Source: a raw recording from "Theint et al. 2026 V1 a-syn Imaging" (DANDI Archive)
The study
The authors inject primary visual cortex (V1) of Thy1-jRGECO1a mice with alpha-synuclein pre-formed fibrils, which seed aggregates, or a control solution. They image the awake mice through a cranial window over the following months to ask how cortical alpha-synuclein pathology affects spontaneous and visually evoked activity.

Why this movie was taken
It is one of many recordings made to compare activity between groups and ages. Male mouse 122, awake and head-fixed, 7 months after injection; the file does not say which injection it got. Upper layers of V1, 102 µm deep. jRGECO1a brightens in neurons and their processes when they fire; it does not report aggregates. Left: fluorescence. Right: rise above each pixel's 30th percentile, black 0% to white +60%, smoothed; faint flickering grain is photon noise. By protocol, gratings drifting in one of 8 directions were shown to the opposite eye for 1 s, with 3 s gray between; onsets and directions are not in the file. An excerpt of 59.6 s: 10 Hz raw frames averaged in fours, 0.4 s per frame. Stated pixel size 1.1 µm. Frames were rigidly aligned; motion in depth remains, bleaching is uncorrected. The picture may be rotated or mirrored. Not chosen for its content; may be uneventful.

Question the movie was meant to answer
Which structures in this field change in brightness during the clip, where, when and how strongly?

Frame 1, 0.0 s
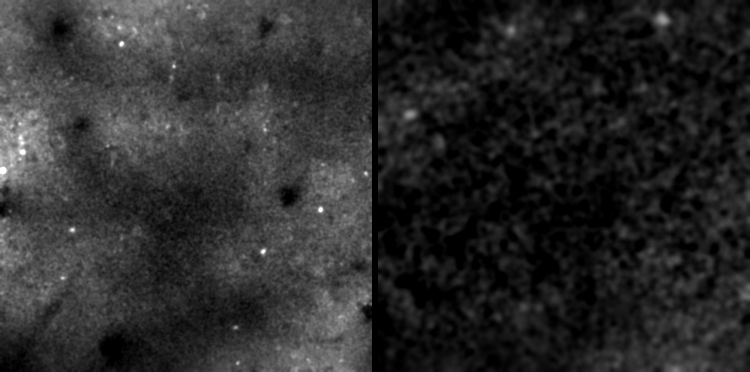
This plane lies 102 µm down in V1 of an awake mouse, probably in layer 1 or its border with layer 2/3, where the tissue is mostly neuropil: apical dendrite tufts of deeper pyramidal cells meshed with local and long-range axons. When these neurons fire, calcium enters through voltage-gated channels, binds jRGECO1a and brightens it, then is pumped out over roughly a second. Synaptic input can also raise calcium locally in dendrites. Gratings shown to the opposite eye should drive some of these processes, while running and arousal could raise many together; the study asks whether alpha-synuclein pathology changes such activity.

The baseline image fits this picture: the indicator fills a diffuse mesh with few clear cell bodies, and the rounded dark gaps are probably blood vessels in cross-section, which lack the indicator. The compact bright puncta may be jRGECO1a held in lysosomes, or lipofuscin; they do not identify aggregates, and brightness alone does not mean firing.

At the start the network is mostly quiet. A few cell- or process-sized spots sit modestly above baseline, perhaps a third of full scale or more, and one corner of the neuropil is faintly raised. That haze could be weak shared activity, bleaching or a small depth shift.

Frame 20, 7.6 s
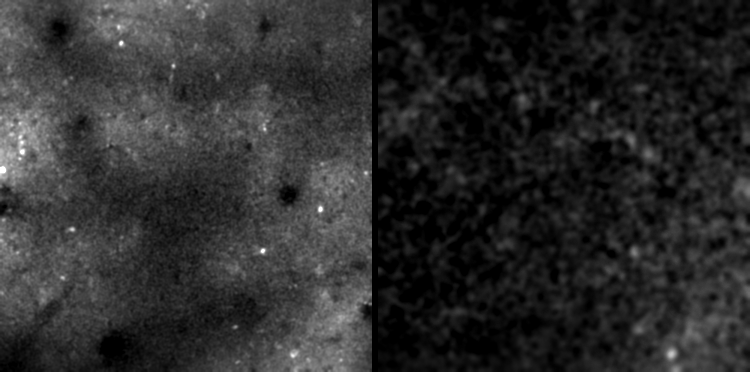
The network fires in brief shared rises of neuropil calcium, with sparse cells or processes firing within and between them. Dendrites and axons across the field rise about 13% by 0.8-1.2 s, ease, and rise again about 12% at 2.8 s. Weaker rises follow at 5.2 s (about 8%) and 6.8 s (about 6%). This spacing is nearer 2 s than 4 s, so the neuropil alone does not trace the grating cycle.

A few compact structures keep better time. Two adjacent spots in the bright neuropil patch approach full scale at 1.2-1.6 s and brighten again at about 5.2 s. A mid-field structure does the same, more weakly the second time. The 4 s return matches the grating cycle, though two repeats without onset times cannot separate visual drive from chance. Other structures follow their own drive: one in the lower lateral field is bright from 2.4 to 3.2 s, and two in the upper field flash near full scale at 6.4-6.8 s, one peaking a frame after the other, the first while the neuropil is still quiet.

At 7.6 s one lower corner stays about 15% up after an earlier dip, with an active spot inside. That return argues against bleaching.

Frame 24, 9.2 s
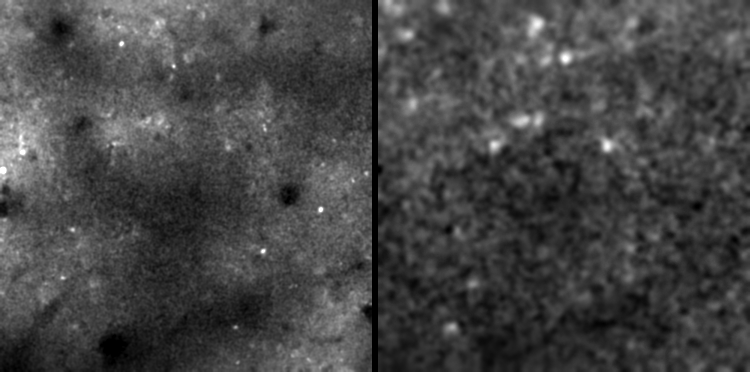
The network drops to near baseline at 8.4 s, then its largest shared rise so far begins within one 0.4 s step. Neuropil across the field is about 11% up by 8.8 s and about 15% by 9.2 s, 10-25% from place to place, strongest over the upper field and the bright neuropil patch. A fast, field-wide rise suggests common input reaching many dendrites and axons together.

Individual cells or processes join at different times within the wave. A structure near the upper edge is already strong at 8.8 s and stays so at 9.2 s, while its neighbour brightens to full scale. At 9.2 s the mid-field structure and the adjacent pair in the bright patch emerge, the same ones that brightened at about 1.2 and 5.2 s, and a small structure in the lower field appears for the first time. The corner spots that stayed lit through 8.4 s fade as the wave rises, so they follow separate drive.

The return of the same compact structures at 4 s intervals now strengthens the case for grating-evoked input. The neuropil rise coincides with them here, but earlier neuropil rises fell between grating-length intervals too, so it is the less reliable marker.

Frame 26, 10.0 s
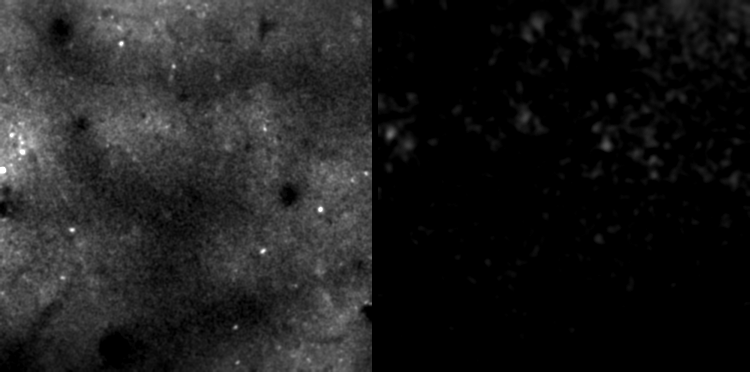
The third appearance of the 4 s group outlasts the shared rise around it. By 9.6 s the neuropil has lost about half its gain, but the adjacent spots in the bright patch and the mid-field structure stay strong, suggesting slightly later or longer firing. One upper neighbour fades, and a faint row of three beads appears along its line, probably varicosities or spines on one axon or dendrite.

At 10.0 s the neuropil falls another 12% or so, to baseline or below over most of the field. The compact structures remain above their surroundings and dim step by step, so the near-blank rise map mostly reflects the falling mesh around them. In Thy1-jRGECO1a mice, grating-driven V1 cells lose half their signal in 0.11-0.18 s (PMC6181368), so calcium clearance after shared input stops is fast enough to explain the drop. The puncta and vessel outlines keep their pattern, which gives no sign of a change of plane. One bead beside the brightest neuropil brightens alone; an isolated change fits a single bouton or process better than tissue movement, though its identity is uncertain.

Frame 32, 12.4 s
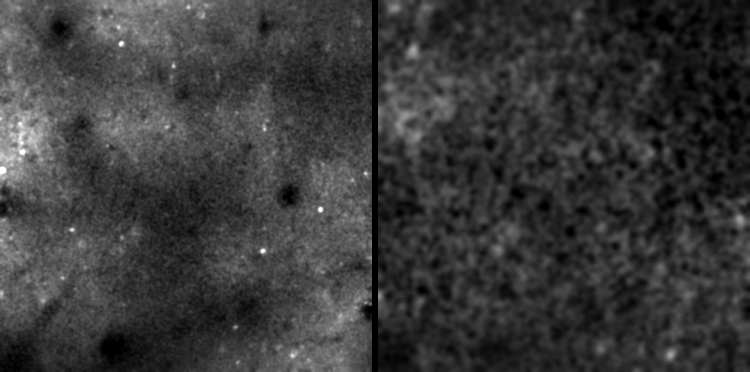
The network begins another shared rise after about two dim seconds. From 10.4 to 11.6 s the neuropil stays near or below its baseline, apart from a faint haze at 10.8 s that is gone by 11.2 s. Being below baseline is not unusual in itself, because the baseline is each place's 30th percentile and about a third of all frames must lie under it. The lone spot beside the brightest neuropil is the same bead that lit at 10.0 s; it fades after 10.8 s while its neighbours hold steady, so local calcium in one bouton or process is a fair guess.

One cell or process at the lateral edge leads: it appears at 11.6 s, peaks at 12.0 s and is fading at 12.4 s. Neuropil around the brightest region rises at 12.0 s, and by 12.4 s dendrites and axons across most of the field are about 10% up, 5-20% from place to place, least in the upper lateral corner. The adjacent pair and the mid-field structure are not yet active. The recent shared rises have come at uneven intervals, so this one alone says little about visual drive.

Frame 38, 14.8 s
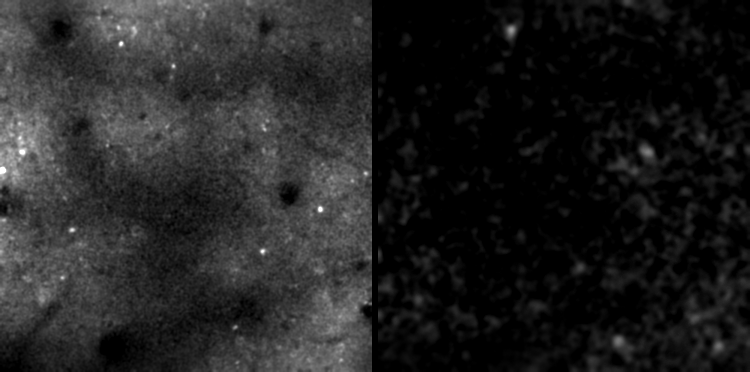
The shared rise holds for about 1.2 s and then fades, and the 4 s group fires inside it. The mid-field structure and its upper-middle neighbour, one of the adjacent pair seen in earlier cycles, emerge together at 12.8 s, both near full scale. The neighbour dims first, by 13.6 s, while the mid-field structure peaks at 13.2 s, is still strong at 13.6 s and has largely cleared by 14.0 s. A structure near the upper edge, also active at 9.2 s, lights at 13.6 s and weakens by 14.0 s. This is the fourth appearance of the mid-field structure, each about 4 s apart, and it now makes a strong case for visual drive. The staggered times fit cells or processes with different tuning or latency receiving the same stimulus, though none can be assigned a direction.

Neuropil dims patchily at 14.0 s and is near baseline by 14.4-14.8 s, as expected once calcium is cleared. The puncta and vessels keep their pattern, so nothing points to a change of plane. A compact spot near the upper edge at 14.8 s appears out of step with the group, so separate drive is likely.

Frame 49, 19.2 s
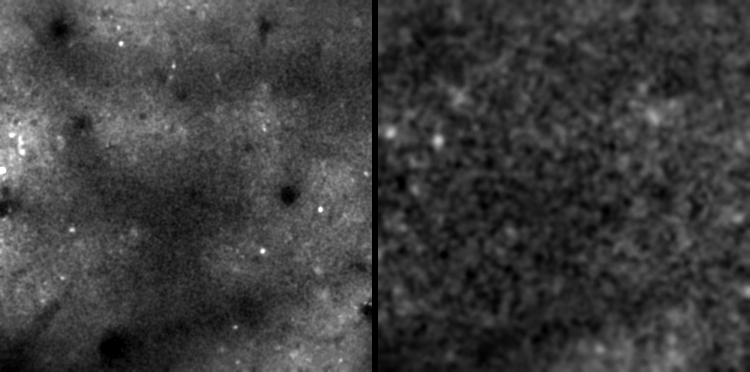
The network produces two more shared rises with sparse local firing between them. At 15.2-15.6 s the neuropil is up about 7-8% across the field, with few compact structures standing out: one at the lateral edge and one near the upper edge. It is gone by 16.0 s.

While the neuropil is dim, the mid-field structure fires again at 17.2-17.6 s and is largely cleared by 18.0-18.4 s, with weaker activity in the lower field at the same moment. This is its fifth appearance at about 4 s intervals, and here it comes without a shared neuropil rise. Its drive therefore does not simply follow the surrounding mesh, as expected if it is a visually driven cell or process.

At 18.4 s three beads light up in an oblique row, one of them already visible at 18.0 s, probably stretches or varicosities of one dendrite or axon. A single bead beside the brightest neuropil is lit from 18.0 to 19.2 s. By 19.2 s a stronger shared rise, about 12%, is under way. It falls midway between two appearances of the mid-field structure, so grating onset alone does not explain it.

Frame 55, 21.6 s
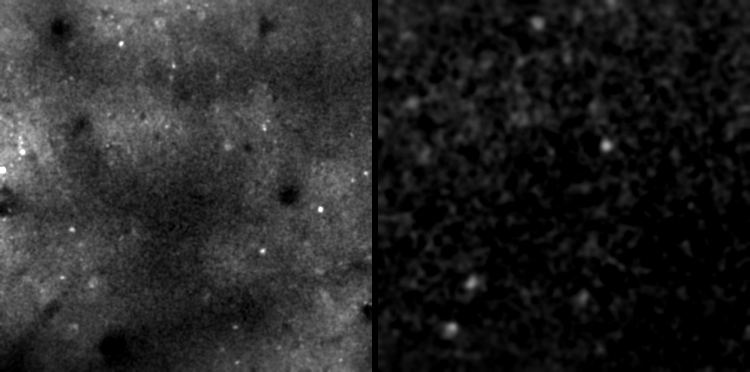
The shared rise decays within about 1.2 s, and the 4 s group then fires on schedule. Neuropil is about 8% up at 19.6 s and near 3% by 20.4 s, as expected if dendrites and axons clear calcium after a brief input. A different compact structure near the brightest neuropil is strong only at 20.0 s.

The upper-edge profile appears at 20.8 s and lasts to 21.6 s. At 21.2 s the mid-field structure reaches about half of full scale or more, for the sixth time at about 4 s intervals, and a small lower-field structure joins it. That lower one was last clearly active at 9.2 s, 12 s earlier, and stayed quiet in the two cycles between. Activity locked to the cycle but present only in some repeats is what a direction-tuned neuron would show, although the grating directions are unknown. Another spot beside it follows at 21.6 s. These rounded profiles, visible in the raw image too, are probably small cell bodies or thick dendrites cut across.

Neuropil also rises about 8% across the field at 21.2 s, then loses most of it by 21.6 s while the compact structures stay lit.

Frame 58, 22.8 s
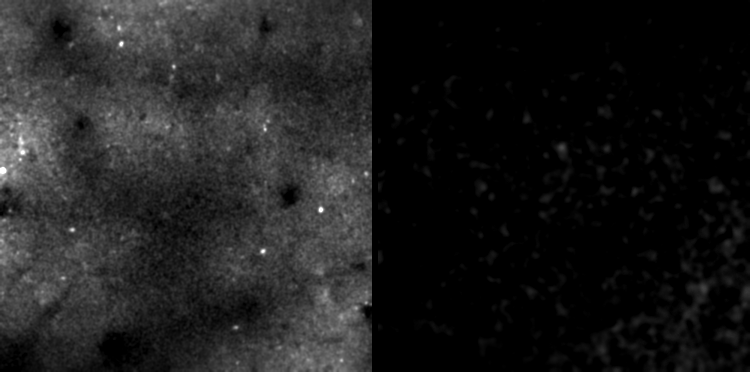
The neuropil enters a deep lull while the cells or processes that fired at 21.2 s clear their calcium. Dendrites and axons fall about 10% further by 22.0 s and reach about 12% below baseline at 22.4 s, almost evenly across the field. The compact structures do not vanish together: relative to their surroundings, the mid-field one falls from about 44% at 21.6 s to 32%, 18% and 15% over the next three frames, and the lower-field one from about 43% to 18% and 9%. They look lost in the rise map mainly because the mesh around them has darkened. Different rates of decay fit each structure clearing calcium on its own, not a shared loss of focus.

Puncta keep their brightness and vessels their outlines, so neither dimmer illumination nor a change of plane is evident. A pause in tonic input to the mesh is probably the cause; the neuropil of V1 is known to fluctuate coherently over at least 200 µm (PMC5519560).

At 22.8 s neuropil in one lower corner is back a few percent above baseline while the upper field stays dark, so recovery begins there.

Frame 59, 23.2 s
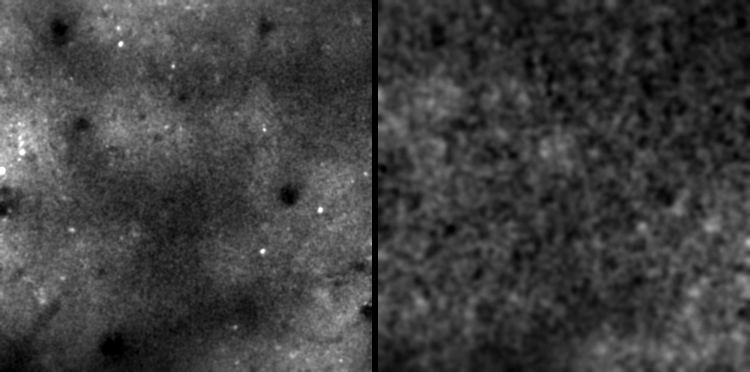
The neuropil brightens almost everywhere within one 0.4 s step, a shared rise out of the preceding lull. Dendrites and axons go from about 5% below to about 12% above baseline, reaching about 20% in the lower corner that recovered first and about 18% around the brightest neuropil, and least in the far upper corner. Common input switching back on across the field is the simplest reading. It comes 4 s after the 19.2 s rise, but another field-wide rise fell at 21.2 s between them, so the interval is weak evidence for grating drive.

No compact structure stands out strongly, only faint patches in the mid-field and toward the lateral edge. The mid-field structure and its partners are quiet, about midway between their expected times, so this rise is not their response. V1 neuropil carries both visual responses and large fluctuations unrelated to the stimulus (PMC5519560), and this could be either. Puncta and vessels are where they were, so the tissue gives no clear sign of having moved.

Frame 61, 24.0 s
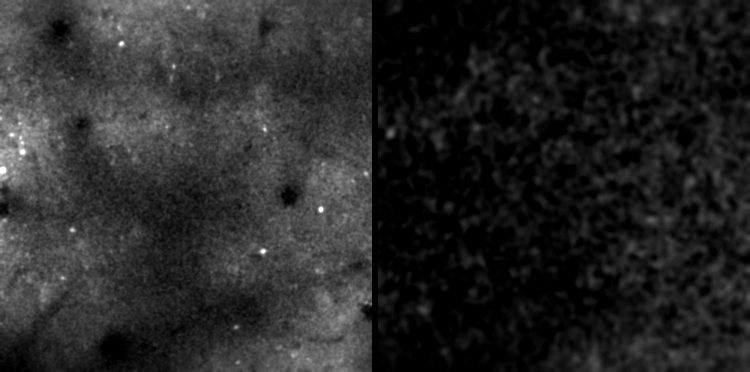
The shared rise fades over the next 0.8 s, consistent with calcium being cleared after a brief common input. The field average falls from about 12% to 7% at 23.6 s and 2% at 24.0 s. Grating-driven V1 cells in Thy1-jRGECO1a mice lose half their signal in 0.11-0.18 s (PMC6181368), so this decline is slower than the indicator alone would impose, and some input probably continued.

The fade is uneven. Dendrites and axons in the upper field nearest the brightest neuropil are back at baseline by 24.0 s, while the opposite lower corner keeps about 8% and the far upper corner about 7%. The input therefore probably ended earlier on one side than the other.

One bead beside the brightest neuropil lights at 24.0 s, as it did at 10.0 and 18.0-19.2 s, while the beads around it hold steady; a bouton or short stretch of process is a reasonable guess. No other cell or process clearly fires in this interval, and the mid-field structure stays quiet.

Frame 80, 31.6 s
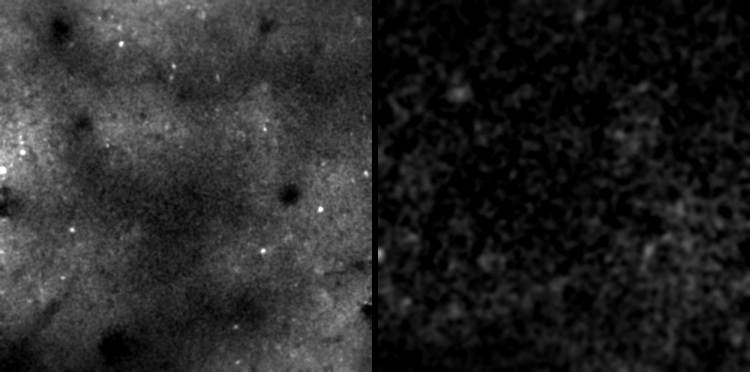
The mid-field structure and its upper-middle neighbour fire twice more on the 4 s schedule they have followed from the start. Both stand out at 24.8-25.2 s, are weak or absent at 26.4 s, and return at 29.2-29.6 s, the mid-field one to near full scale. With eight appearances spaced by the grating cycle, visual drive is by far the best reading. Neuropil is near baseline both times, so a wider shared rise is not needed for them to fire.

The largest regional event is separate. Neuropil in the lower corner opposite the brightest neuropil climbs to about 22% at 27.2 s while the upper field stays near 4%, with a compact structure on its margin lit from 27.2 to 28.8 s. Input here was local to one patch of mesh. Another structure in that part of the field nears full scale at 26.4 s and fades in the next frame, as brief firing would.

The neuropil dips about 8% below baseline in the single frame at 28.0 s and is back to 5% above at 28.4 s. Puncta and vessels do not change, but so brief a dip has no clear cause. A shallower lull follows at 30.8-31.2 s.

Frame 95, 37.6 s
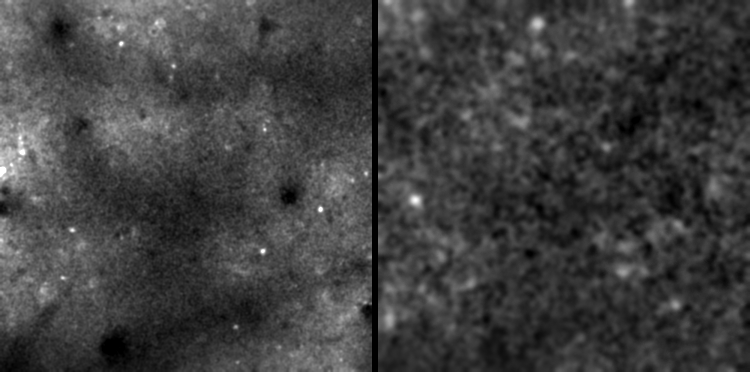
The network alternates lulls with two strong shared rises, and the 4 s group keeps time through both. The mid-field structure and its upper-middle neighbour fire at 33.2 s and are still visible at 33.6 s, when nearly all the neuropil has fallen below baseline. The lull deepens at 34.0 s, then dendrites and axons rise to about 9% across the field by 35.2 s. Within that rise one cell or thick process in the lower lateral field brightens at 35.2 s, nears full scale at 35.6 s, and is still above its surroundings at 36.0 s. By then the neuropil has dropped to about 12% below baseline in a single step, where it stays at 36.4 s.

A second rise follows, about 11% at 37.2 s and 13% at 37.6 s almost everywhere. The mid-field structure fires at 37.2 s, the tenth time at about 4 s intervals, while the rounded upper-edge profile, probably a small cell body, is strongest at 37.6 s. A compact structure beside the brightest neuropil also flashes at 37.6 s. Here common input and the probable grating response coincide. Puncta and vessels hold their pattern through the lulls, so pauses in shared input are the likeliest cause of them.

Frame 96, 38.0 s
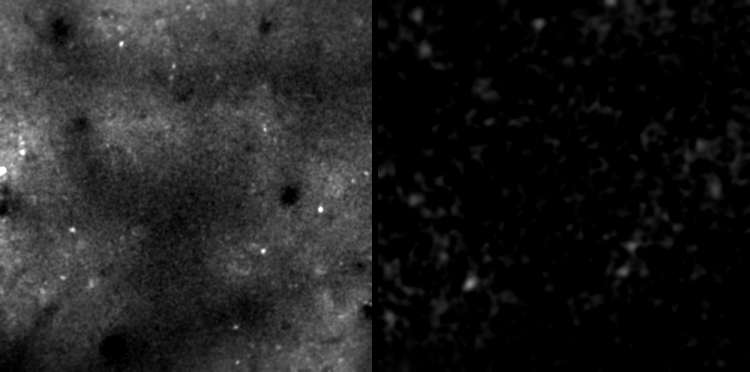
The shared rise collapses within one 0.4 s step as input to the mesh probably stops and calcium is cleared. Dendrites and axons that were about 13% up now average about 3% below baseline, with only scattered weak rises, mostly on the side away from the bright patch. The speed is not a problem for this reading: grating-driven V1 cells in Thy1-jRGECO1a mice lose half their signal in 0.11-0.18 s (PMC6181368), two or more half-decays in this interval. The fall is close in speed to the 36.0 s drop. The beads, puncta and vessel outlines keep their overall pattern, so a change of plane is not needed, although a very small one cannot be excluded.

The compact structure beside the brightest neuropil falls from near full scale to a faint trace, and the mid-field structure has largely cleared, both as expected from brief firing. The upper-edge profile keeps about half of its signal. One lower-field structure emerges at about half of full scale, also visible in the raw image, and is probably firing as the others finish; it was similarly active, late in the cycle's response, at 21.6 s.

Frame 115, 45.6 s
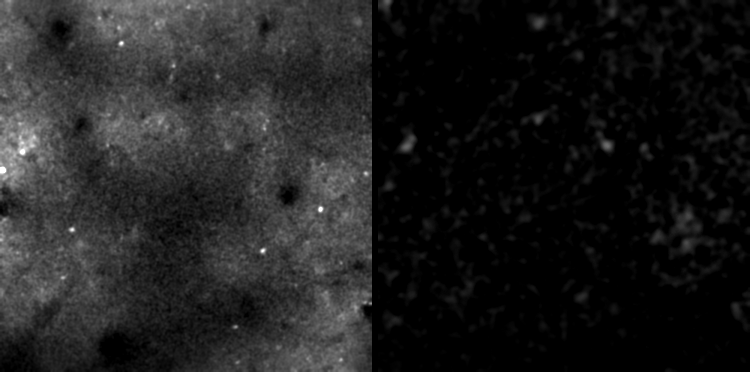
The 4 s group fires twice more while the shared neuropil signal stays modest and uneven. From 39.2 to 41.2 s dendrites and axons are up only about 3-6% on average, but reach about 18% in the lower lateral corner at 40.4 s and are near baseline in parts of the upper field, so this is regional input. A structure near the upper edge, different from the cycling profile, is bright from 38.8 to 39.6 s. The one clear field-wide rise comes at 44.8 s, about 8%, after a lull at 43.2-43.6 s that takes the neuropil to about 9% below baseline.

The mid-field structure and the upper-edge profile stand out at 41.2-41.6 s and again at about 45.2 s, both inconspicuous between. With the mid-field structure these are the eleventh and twelfth appearances at about 4 s intervals. The lower-field structure seen at 9.2 and 21.2 s joins at 41.6 s but not at 45.2 s, again firing in only some cycles as a direction-tuned neuron might. At 42.4 s three other compact structures light together in the lower field after the group has faded, which suggests separate drive.

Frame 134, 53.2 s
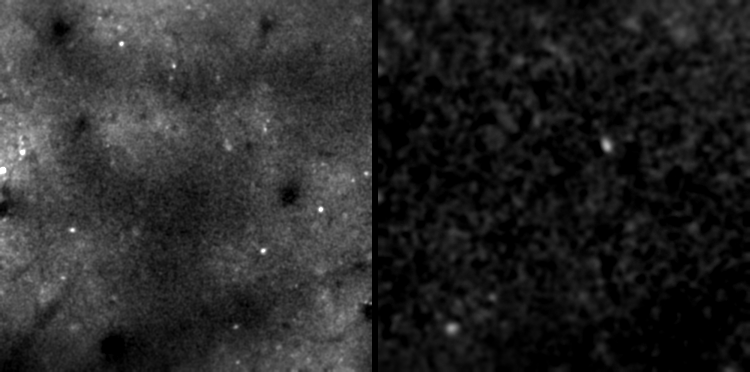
The mid-field structure fires at 49.2-49.6 s and 53.2-53.6 s, still spaced by the grating cycle, while other structures take the opposite phase. In the lower corner a compact pair is bright from 46.4 to 48.0 s, and one near it reaches full scale at 52.0 s, both times while the mid-field structure is quiet. The member of that pair lit longest has dimmed around each mid-field response since the start. It could be suppressed during the grating or driven when the grating ends; without onsets these cannot be told apart. The small structure beside the large lower vessel at 53.2 s is the one active at 9.2, 21.2 and 41.6 s, always in step with the mid-field structure but only in some cycles. The upper-edge profile accompanies the group only weakly now.

Dendrites and axons build slowly to about 8% at 47.6 s, highest in the lower lateral field, where a separate compact structure nears full scale. They fall in one step to about 10% below baseline at 48.4 s, dip again at 50.0 s, and recover to about 6% at 50.8-51.2 s. Puncta and vessels stay in place, so these are probably lulls in shared input.

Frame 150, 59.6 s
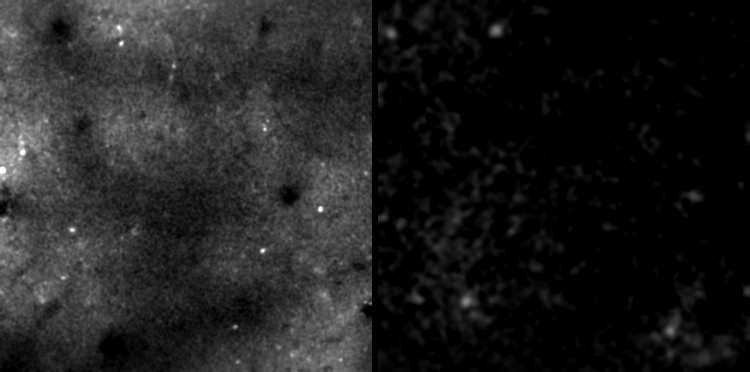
The neuropil passes through its deepest lulls, yet the 4 s group still responds. The mid-field structure remains strong at 53.6 s and decays through 54.4 s, and it fires again at 56.8-57.2 s, weaker but on time, so every cycle in the clip contains a response from it. Its upper-middle neighbour and the upper-edge profile brighten with it at 56.8-57.2 s, the latter lasting to 58.0 s. Persistent recurrence at the grating period strengthens the case for visual drive.

Neuropil falls to about 11% below baseline at 54.4 s and about 15% below at 56.0-56.4 s, nearly evenly across the field, and recovers to about 4% above by 57.2 s. Puncta keep their brightness through these lulls, which argues against dimmer illumination or detector loss, and the fine structure keeps its pattern, which argues against a large depth shift. A field-wide pause in tonic firing and synaptic input is the likeliest cause; neuropil in V1 is known to vary coherently over at least 200 µm (PMC5519560). The neuropil also ends slightly lower than it began, perhaps from bleaching.

A brief spot beside the brightest neuropil at 55.2 s and one near the upper edge at 59.6 s lie close to puncta and are harder to interpret.

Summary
Upper-layer V1 neuropil mixes dendrite tufts and axons. Firing and synaptic input raise calcium, which brightens jRGECO1a until calcium is cleared. A small set of compact structures, probably small cell bodies or thick processes cut across, brightened every 4.0 s throughout the clip, matching the grating cycle. The clearest, in the mid-field, peaked at about 1.2-1.6 s and every 4 s after, in all 15 cycles, typically 35-40% above its surroundings, and halved in about 0.4 s. Its upper-middle neighbour, an upper-edge profile and a lower-field structure kept the same time. A few others, in the lower corners, did the opposite.

Neuropil rose and fell together over the whole field, from about 15% above to 15% below baseline, at irregular times. Its rises (0.8-1.2, 2.8, 9.2, 12.4-13.2, 19.2, 23.2, 35.2, 37.6, 44.8 and 47.6 s) do not follow a simple 4 s rhythm. Averaged over cycles it moved only about 4%, with two bumps per cycle. Its fast falls are within reach of calcium clearance, since grating-driven cells in these mice lose half their signal in 0.11-0.18 s (PMC6181368).

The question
Largely answered for brightness. Neuropil changes most widely: up 8-15% in shared rises, and about 9-16% below baseline in lulls at 22.0-22.4, 36.0-36.4, 43.6, 48.4, 50.0, 54.4 and 56.0-56.4 s. Compact structures change most strongly, to near +60%: the 4 s group, plus sparse events such as the upper-field spots at 6.4-6.8 s and lower lateral ones at 26.4, 35.6, 47.6 and 52.0 s. One patch, a lower corner, rose alone to about 22% at 27.2 s. Puncta held steady in the lulls and fine structure kept its pattern, so illumination loss and large depth motion are unlikely; small depth shifts cannot be excluded. The period points to grating responses, but without onsets the movie cannot give latency or direction tuning, nor the injection received or any effect of pathology.

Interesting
1. The 4 s group fired whether neuropil was high or low, so its drive is not just the shared signal. Confidence is high that it follows a 4 s period, moderate that the grating causes it. Align to recorded grating onsets, and repeat with blank trials.

2. Some structures responded in only some cycles: one near the large lower vessel fired clearly at 9.2, 21.2, 41.6 and 53.2 s, always in step. Direction tuning could explain this; so could unreliable responses. Confidence is low to moderate. Sort many trials by direction.

3. Structures in the lower corners were lowest when the group peaked and highest about 2 s later. They could be suppressed by the grating or driven by its offset. Confidence is moderate for the opposite phase, low about cause. Vary grating duration: an offset response should move with the end, suppression should last as long as the grating.

4. Neuropil lulls spanned the field. In other V1 recordings neuropil varies coherently over at least 200 µm and depends on brain state (PMC5519560). Arousal is a guess here; record pupil and running, with a calcium-insensitive second fluorophore to check for motion.

